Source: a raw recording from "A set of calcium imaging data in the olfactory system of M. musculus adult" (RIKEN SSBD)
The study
Two-photon GCaMP imaging in living adult mice, of olfactory sensory neurons or of mitral/tufted cell dendrites in olfactory bulb glomeruli, under controlled nasal airflow and odor delivery. The collection varies airflow rate, odor, dilution, and periodic versus continuous airflow; each movie is one trial.

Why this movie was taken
It is one trial with 'Hex' (hexanoic acid or hexanal; unsure) at 1:100 under continuous airflow instead of sniff pulses; the odor itself may be pulsed. Odor, dilution and airflow are inferred from file labels, and the cell type (mitral/tufted) is also inferred. The GCaMP variant is not recorded. Both panels show the same 509 x 24 µm strip, 0.66 µm per pixel. Top: gray fluorescence, lightly smoothed. Bottom: dF/F against the 47-52 s mean, blurred; black no change, red +30%, yellow +80%, white +150% or more (clipped), blue -25%, cyan -50%. 207 frames, 0.106 s apart, each averaging 3 scans, cover 47.0-68.8 s of a 76 s recording. Stimulus times are not recorded; onset near 54 s is only inferred from sampled trials of the series. No motion or bleaching correction; detector offset not subtracted.

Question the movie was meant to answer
Does fluorescence in this strip change during the odor trial under continuous airflow, and if so where, when and in what direction?

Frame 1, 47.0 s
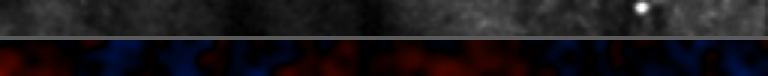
The strip probably crosses several glomeruli of the olfactory bulb, where mitral and tufted cells spread their apical dendritic tufts. In each glomerulus, the axons of sensory neurons sharing one odorant receptor release glutamate onto these tufts, while periglomerular and short-axon cells inhibit both sides of the synapse. Depolarised tufts admit calcium, and GCaMP brightens; inhibition of ongoing firing can dim it. Breathing normally delivers odor in pulses, and sensory neurons are also known to respond to airflow itself. Continuous airflow removes that rhythm, so the trial asks which glomeruli Hex excites or suppresses, and whether the response lasts or adapts.

For now the tissue appears to be at rest, as expected well before the inferred onset near 54 s. Indicator-bearing neuropil forms broad, moderately bright territories, one roughly 100 µm wide, about the size of a glomerulus; darker gaps between them may be glomerular borders or vessels. One compact spot under 10 µm across is far brighter, perhaps a small soma or an unhealthy, indicator-filled cell. The dF/F patches are weak and of both signs, with no territory standing out as a unit, which fits noise plus perhaps some spontaneous activity around the 47–52 s baseline.

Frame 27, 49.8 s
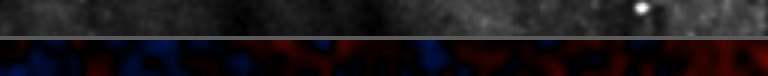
The tufts remain at rest, with no lasting change in calcium, but their resting fluorescence is not wholly random. The largest swings are in the territory just before the compact bright spot, which dips as a whole by about 10% at 47.4 and again at 48.1 s, then rises by about 7% at 48.7 s. The roughly 100 µm territory next to it is about 5% up near 47.9 s and 9% down at 49.2 s. Each swing lasts only two to four frames, far below +30%, and none counts as a response.

The two halves of a territory rise and fall together, while neighbouring territories move independently. Shared input within each glomerulus would explain this: mitral and tufted cells of one glomerulus are known to be coupled electrically and through glutamate spillover, so their tufts tend to fluctuate together. Laser flicker would move all territories at once. A small focus change cannot be ruled out, but the compact spot holds its place throughout. Its constant brightness says little about its calcium, because it is saturated in this view.

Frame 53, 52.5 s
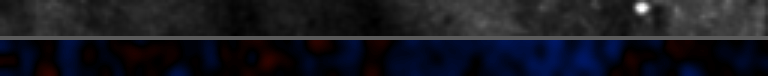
The tufts appear to be firing in brief spontaneous bursts, one glomerulus-sized group at a time, with no sustained response. At 50.2–50.3 s the territory just before the compact bright spot, about 70 µm wide, brightens as a unit by 10–12%, along with a weaker rise of about 6% in a dimmer territory farther away, while the neuropil beyond the spot is about 7% down. These rises are gone by 50.4–50.5 s. The territory before the spot brightens again by about 8% at 51.3 s and 9% at 51.9 s; the roughly 100 µm territory next door shows only a 5% flicker around 50.7 s.

This strengthens the case for spontaneous glomerular activity: the changes fill territories visible in the resting fluorescence, and neighbours move independently, which noise or a field-wide artefact would not readily produce. Tissue movement is not excluded, though the compact spot stays put. Shared input within each glomerulus, with local inhibition ending each burst, is a likely mechanism. The changes keep no steady beat. The weak dimming across two territories at 52.5 s may only mean fewer bursts than in the baseline average. Nothing here needs odor.

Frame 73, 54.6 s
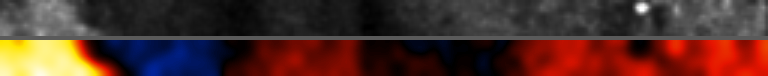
The glomeruli have begun a fast, selective response, probably to Hex, since it starts near the inferred onset, although stimulus times are not recorded. Activity stays at flicker level through 54.4 s. At 54.5 s the glomerulus cut off by the strip's end and the tufts beyond the compact bright spot rise together by about 15%; 0.1 s later the cut-off glomerulus is above +100% across the roughly 60 µm in view, ending at a sharp border. Its sensory axons probably carry a Hex-sensitive receptor and are driving its tufts strongly.

The adjoining territory, about 70 µm wide, dims by some 10% at the same time. Periglomerular or short-axon cells probably suppress its ongoing activity or sensory input; scattered light from its bright neighbour would do the opposite. In other work, calcium suppression in these tufts was nearly always matched by a fall in the glutamate reaching them (PMC8059884), so weaker sensory drive is a strong possibility. The next territory rises about 15%, and those on both sides of the compact spot 20–25%, suggesting weaker or later excitation. The roughly 100 µm territory barely changes.

The spot keeps its place, which argues against a large tissue shift. The dimming at 52.5 s was gone by 52.8 s, so it was only flicker.

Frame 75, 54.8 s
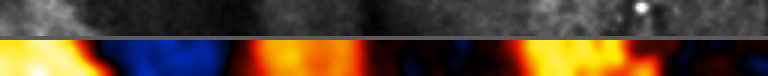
The odor response is spreading to more glomeruli, in sequence. Two territories that looked weakly excited were just later. The roughly 70 µm territory beyond the dimmed one climbs from about +15% to +60%, and the one before the compact spot from about +20% to +85%, mostly within the first 0.1 s. The cut-off glomerulus peaked near +135% at 54.7 s and has begun to fall. In other work, glomeruli with weaker responses to an odor tended to be activated later (PMC12236928), as expected if their receptors bind it less well, which could contribute to the order.

The neuropil beyond the spot does the opposite, falling from about +25% to baseline in 0.2 s, so it belongs to a different glomerulus. It peaked first, and its brief rise may be excitation cut short by local inhibition. Such a fall is fast for calcium clearance and many GCaMPs, so slight movement may contribute. The suppressed territory deepens from about −10% to −16% and the roughly 100 µm one stays flat, so responses remain glomerulus-specific.

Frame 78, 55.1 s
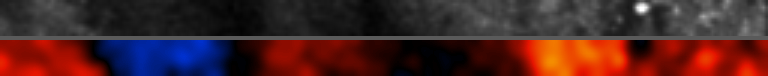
The excited tufts are already shedding calcium, each glomerulus at its own pace, so this first response is transient. The cut-off glomerulus drops from about +115% to +20% within 0.3 s, and the roughly 70 µm territory from +60% to about +15%. The one before the compact spot holds until 54.9 s, then eases to about +45%. Such steep decay suggests that firing has nearly stopped, probably through feedback inhibition or waning sensory drive, and that the indicator is fast.

The neuropil beyond the spot moves in opposition: it sinks to about −17% by 55.0 s, then jumps to about +20% in one frame. Its earlier rise may therefore have been one cycle of a rhythm, perhaps excitation alternating with inhibition, or input arriving in pulses. Two rises cannot establish that, and slight focus shift remains possible. The suppressed territory stays between −16% and −19%, so its inhibition outlasts its neighbour's peak.

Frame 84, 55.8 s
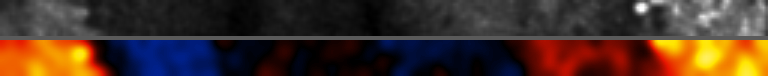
The excited glomeruli are now cycling: the fall at 55.1 s was a trough between beats. The tufts beyond the compact spot rise first, to about +70% at 55.3 s; the cut-off glomerulus reaches nearly +150% at 55.4 s, and the roughly 70 µm one about +37% at 55.5 s. The one before the spot shows only a small late bump, to about +33% at 55.6 s, as it declines. The tufts beyond the spot then fall back to baseline and jump again at 55.8 s.

Peaks recur about every 0.6 s in the same order as before, suggesting a shared clock near 1.7 Hz with a preferred phase for each glomerulus. No such rhythm stood out before the response, so the clock becomes visible only with the stimulus. Pulsed odor or air delivery, or breathing that carries odor in rhythmically, would fit, despite the continuous-airflow label; rhythmic inhibition is also possible. Movement cannot easily explain staggered peaks beside a steady spot.

The suppressed territory stays dim throughout but is not quite flat: it deepens to about −19% just after its neighbour's peak and eases to −13% by 55.8 s, a weak ripple on sustained suppression.

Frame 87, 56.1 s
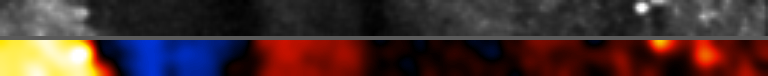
The glomeruli complete another cycle in the same order, which strengthens the case for one rhythmic drive with a fixed phase for each. The tufts beyond the compact spot are near their peak of about +70% at 55.8 s and fall to about +16% by 56.1 s. The cut-off glomerulus peaks just under +150% at 56.0 s, and the roughly 70 µm territory rises last, to about +20%. Each follows its previous peak by roughly 0.6 s.

The cycles adapt unequally. The 70 µm territory has weakened from +60% through +37%, and the one before the spot subsides below +20% with no clear new peak, while the cut-off glomerulus and the tufts beyond the spot stay strong. Receptor adaptation or growing inhibition could explain this.

Two foci about 10 µm across beyond the spot keep more calcium than the surrounding neuropil, probably thicker dendrites or small somata that clear it more slowly.

The suppressed territory deepens from about −13% to −19% as its neighbour peaks, repeating its dip in the previous cycle about 0.1 s after the peak. This phase is what one would expect if each volley recruits more inhibition, or if the same rhythmic drive suppresses it directly.

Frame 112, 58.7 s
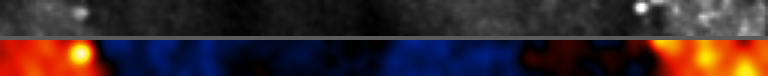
The glomeruli keep beating, with adaptation limited to some of them. The cut-off glomerulus peaks at 56.6, 57.2, 57.8 and 58.4 s, each time near +140–145% and falling only to +33–41% between. The tufts beyond the compact spot lead every beat by about 0.1 s and grow from about +70% to +85%; at 58.7 s they are already near +50% while the cut-off glomerulus is in its trough. The roughly 70 µm territory follows last, shrinking from +23% to about +14%, and the one before the spot has sunk almost to baseline, apart from brief rises of up to 16%. Other work finds such adapting and facilitating patterns already in the glutamate input to these tufts (PMC8059884). Beats vary by only a few hundredths of a second, which favours machine-timed delivery over free breathing, without proving it.

A 10 µm focus at the cut-off glomerulus's border accumulates calcium, its troughs climbing from about +70% to nearly +100%. It may be a soma or thick dendrite that clears calcium slowly.

The territory beside the cut-off glomerulus eases slightly, averaging about −14%, and still dips after each neighbouring peak. The roughly 100 µm one averages about −4%, with dips to −10%, perhaps from slowly recruited lateral inhibition.

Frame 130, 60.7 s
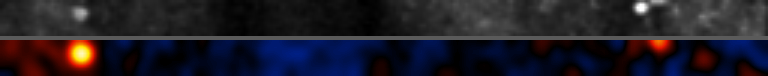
The odor drive has probably just ended. Through 60.3 s the glomeruli keep their 0.6 s rhythm: the tufts beyond the compact bright spot peak at 58.9, 59.4 and 60.0 s, reaching +80–90%, and the cut-off glomerulus follows each by about 0.1 s, near +140% at 59.0, 59.6 and 60.2 s. That is its tenth peak since onset. At 60.7 s, when the tufts beyond the spot should peak again, they are just below baseline, and the cut-off glomerulus has fallen below +10%. Odor clearing from the nose, or an end to pulsed delivery, would explain this, though one missed beat could also be a paused breath.

The suppressed territory, steady near −13% during the beats, recovers to about −3% as its neighbour falls silent, as expected if that activity recruits the inhibition, or if odor suppressed it directly. The roughly 70 µm territory, whose beats had shrunk to a few percent, drops to −10%. The border focus still holds near +100% or more, probably a soma or thick dendrite clearing calcium slowly. The roughly 100 µm territory remains about 5% below baseline on average, a weak suppression that outlasts single flickers.

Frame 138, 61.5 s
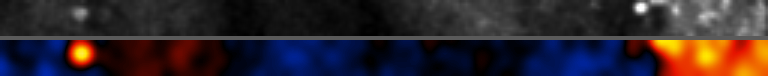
The odor has probably gone for the cut-off glomerulus, but the tufts beyond the compact bright spot switch from beating to sustained activity, so not every glomerulus falls silent. The cut-off glomerulus sinks to about −8 to −10% and shows no peak near 60.8 or 61.4 s, two missed beats that a single skipped breath would not explain. The tufts beyond the spot climb from about −10% at 60.6 s to +35% by 60.9–61.0 s, then to about +50% at 61.4–61.5 s, with no trough of the former kind.

Rebound after inhibition, an odor-off response, or excitation by airflow alone could keep these tufts firing; the frames cannot separate these. Neurons beside glomeruli that respond selectively to odor offset are known (PMC3578271), so an off response is plausible. Lateral movement is unlikely, with the spot steady and its other neighbour showing only brief dips.

The formerly suppressed territory now sits about 5–8% above baseline, which fits release from inhibition. The roughly 70 µm territory instead swings from excitation to about −10 to −16%, so its own inhibition or adaptation outlasts the odor. The border focus is still near +80%, outlasting its tufts by about a second, so it clears calcium slowly or keeps firing.

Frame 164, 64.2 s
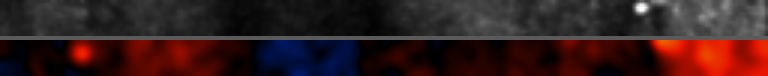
The glomeruli are in a slow after-phase, with calcium no longer beating at the 0.6 s rhythm. The tufts beyond the compact bright spot hold near +45–50% until about 62.6 s, then decline to about +25–30% by 64.2 s. The same tufts earlier lost far more calcium within a fraction of a second, so this decline probably reflects waning firing rather than passive clearance. The foci and neuropil that brighten are largely those that brightened at each odor beat, which favours real activity over a shift of focus. Fading airflow-evoked input, an odor-off response or rebound excitation could sustain it.

The border focus falls smoothly from about +80% to +30%, with a time constant of some 2 s. This supports slow clearance in a soma or thick dendrite, without ruling out declining firing.

The formerly suppressed territory holds about 10% above baseline. This overshoot suggests rebound or lost tonic inhibition, beyond simple release. Meanwhile the cut-off glomerulus climbs from −8% to baseline and the roughly 70 µm territory from −11% or lower to about −6%, as if inhibition or adaptation is wearing off; bleaching would not reverse. Changes just before the spot keep reversing and are only flicker.

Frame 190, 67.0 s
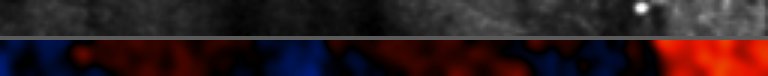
The after-phase is winding down in most glomeruli, and the tufts beyond the compact bright spot are losing activity too, though slowly and unevenly. Their calcium rises briefly to about +44% at 64.8 s, then averages near +28% around 65.5 s and +25% around 66.5 s, with about +30% at 67.0 s. Six seconds after beating stopped, a brief rebound is a poor explanation. Waning tonic firing, perhaps driven by airflow or released from inhibition, fits better, although a lasting small focus shift could raise fluorescence too.

The roughly 100 µm territory, weakly suppressed during the odor beats, now drifts above baseline, averaging about +5% and reaching +16% at 66.4 s. This may be a weak, late rebound or spontaneous bursting after inhibition lifts; it is small enough that slight focus drift could contribute.

The formerly suppressed territory gives up part of its overshoot, from about +10% to +5%, as if its excitation and inhibition are rebalancing. The border focus fades to about +10%, consistent with slow calcium clearance. The cut-off glomerulus sits only about 4% below baseline and the roughly 70 µm territory about 5%, so little inhibition or adaptation remains.

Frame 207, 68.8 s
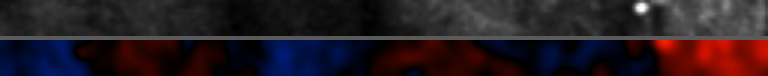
The tufts beyond the compact bright spot are still slowly losing activity. Their average goes from about +30% at 67.0 s through a brief rise to +37% at 67.5 s, down to about +18% at 68.0 s, and after a partial recovery near 68.5 s ends close to +18%. The foci remain only slightly brighter than the neuropil between them, about +20% against +15%; these may be thicker dendrites or somata that clear calcium slowly or still fire. Waning tonic firing is likely, but a slow return of focus would look similar.

Elsewhere the glomeruli are close to rest. The formerly suppressed and the roughly 100 µm territories are each about 5% above baseline, the border focus has cleared, and the cut-off glomerulus and the 70 µm territory sit only about 4% below baseline, after recovering from −8% and below. Lingering inhibition or adaptation explains such recovery better than bleaching.

Overall, the trial shows glomerulus-specific excitation and suppression from about 54.5 to 60.5 s, beating ten times despite the continuous-airflow label, with an aftereffect that had not fully ended.

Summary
In olfactory bulb glomeruli, sensory axons sharing one receptor excite mitral and tufted cell tufts, while local interneurons inhibit them; GCaMP reports the resulting calcium. Until 54.4 s the tufts showed only weak, glomerulus-sized fluctuations, probably spontaneous. From about 54.5 s, near the inferred odor onset, the glomerulus cut off by the strip's end rose above +100%, while its neighbour dimmed by 10–20%, through lateral inhibition or reduced sensory input. Three other territories, including the tufts beyond the compact bright spot, rose with different timing. The cut-off glomerulus then beat ten times, every 0.60 s, until about 60.5 s; the tufts beyond the spot led each beat by about 0.1 s and grew to +90%. The roughly 70 µm territory and the one just before the spot faded, consistent with adaptation or growing inhibition. When the beats stopped, the cut-off glomerulus and the 70 µm territory dipped below baseline and then recovered, the suppressed neighbour overshot to about +10%, and the tufts beyond the spot switched to sustained activity, near +50% at 61.5 s and still about +18% at 68.8 s.

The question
Yes, fluorescence changes, and the movie answers where, when and in which direction clearly; it answers only partly whether Hex is the cause. The 47.0 s frame shows rest. At 54.6 s the cut-off glomerulus is strongly excited, its neighbour suppressed, and other territories moderately raised. At 56.1 s excitation and suppression persist, with the tufts beyond the spot near a trough. At 61.5 s those tufts are strongly active and the cut-off glomerulus is silent; at 68.8 s a weaker rise remains. Opposite, staggered changes beside a steady spot argue against movement alone, and the recovery of late dimming argues against bleaching. Percentages understate changes in dim territories because the detector offset is included. Without stimulus times, a blank trial or repeats, odor, airflow and breathing cannot be separated.

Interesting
1. Glomeruli beat near 1.7 Hz with different phases, despite the continuous-airflow label. The beats are regular to a few hundredths of a second, start and stop with the response, and have no counterpart before or after it. Machine-timed odor or air pulses therefore seem likelier than free breathing or rhythmic inhibition. I am confident of the rhythm, not its source. Record respiration, nasal flow and odor valve timing, and compare odor-free airflow.

2. The tufts beyond the spot change from beating to sustained activity as the cut-off glomerulus falls silent. This could be an odor-off response, airflow excitation or lost inhibition. The switch is clear; its mechanism is a guess. The same foci brighten as during the beats, so activity is likelier than focus shift, which could still add to the slow tail. Repeat with volumetric imaging and a calcium-insensitive label, vary odor duration, and image sensory axons too.

3. The suppressed territory carries a weak ripple, about 2% in amplitude, deepest about 0.1 s after its active neighbour peaks, on a steady suppression near −14%, then overshoots. Lateral inhibition with rebound is plausible, at moderate confidence. Direct loss of sensory drive is a serious alternative: in other work, suppressed calcium in these tufts was nearly always matched by reduced glutamate input (PMC8059884). Silence the neighbour optogenetically or image glutamate and calcium together, with both glomeruli whole.

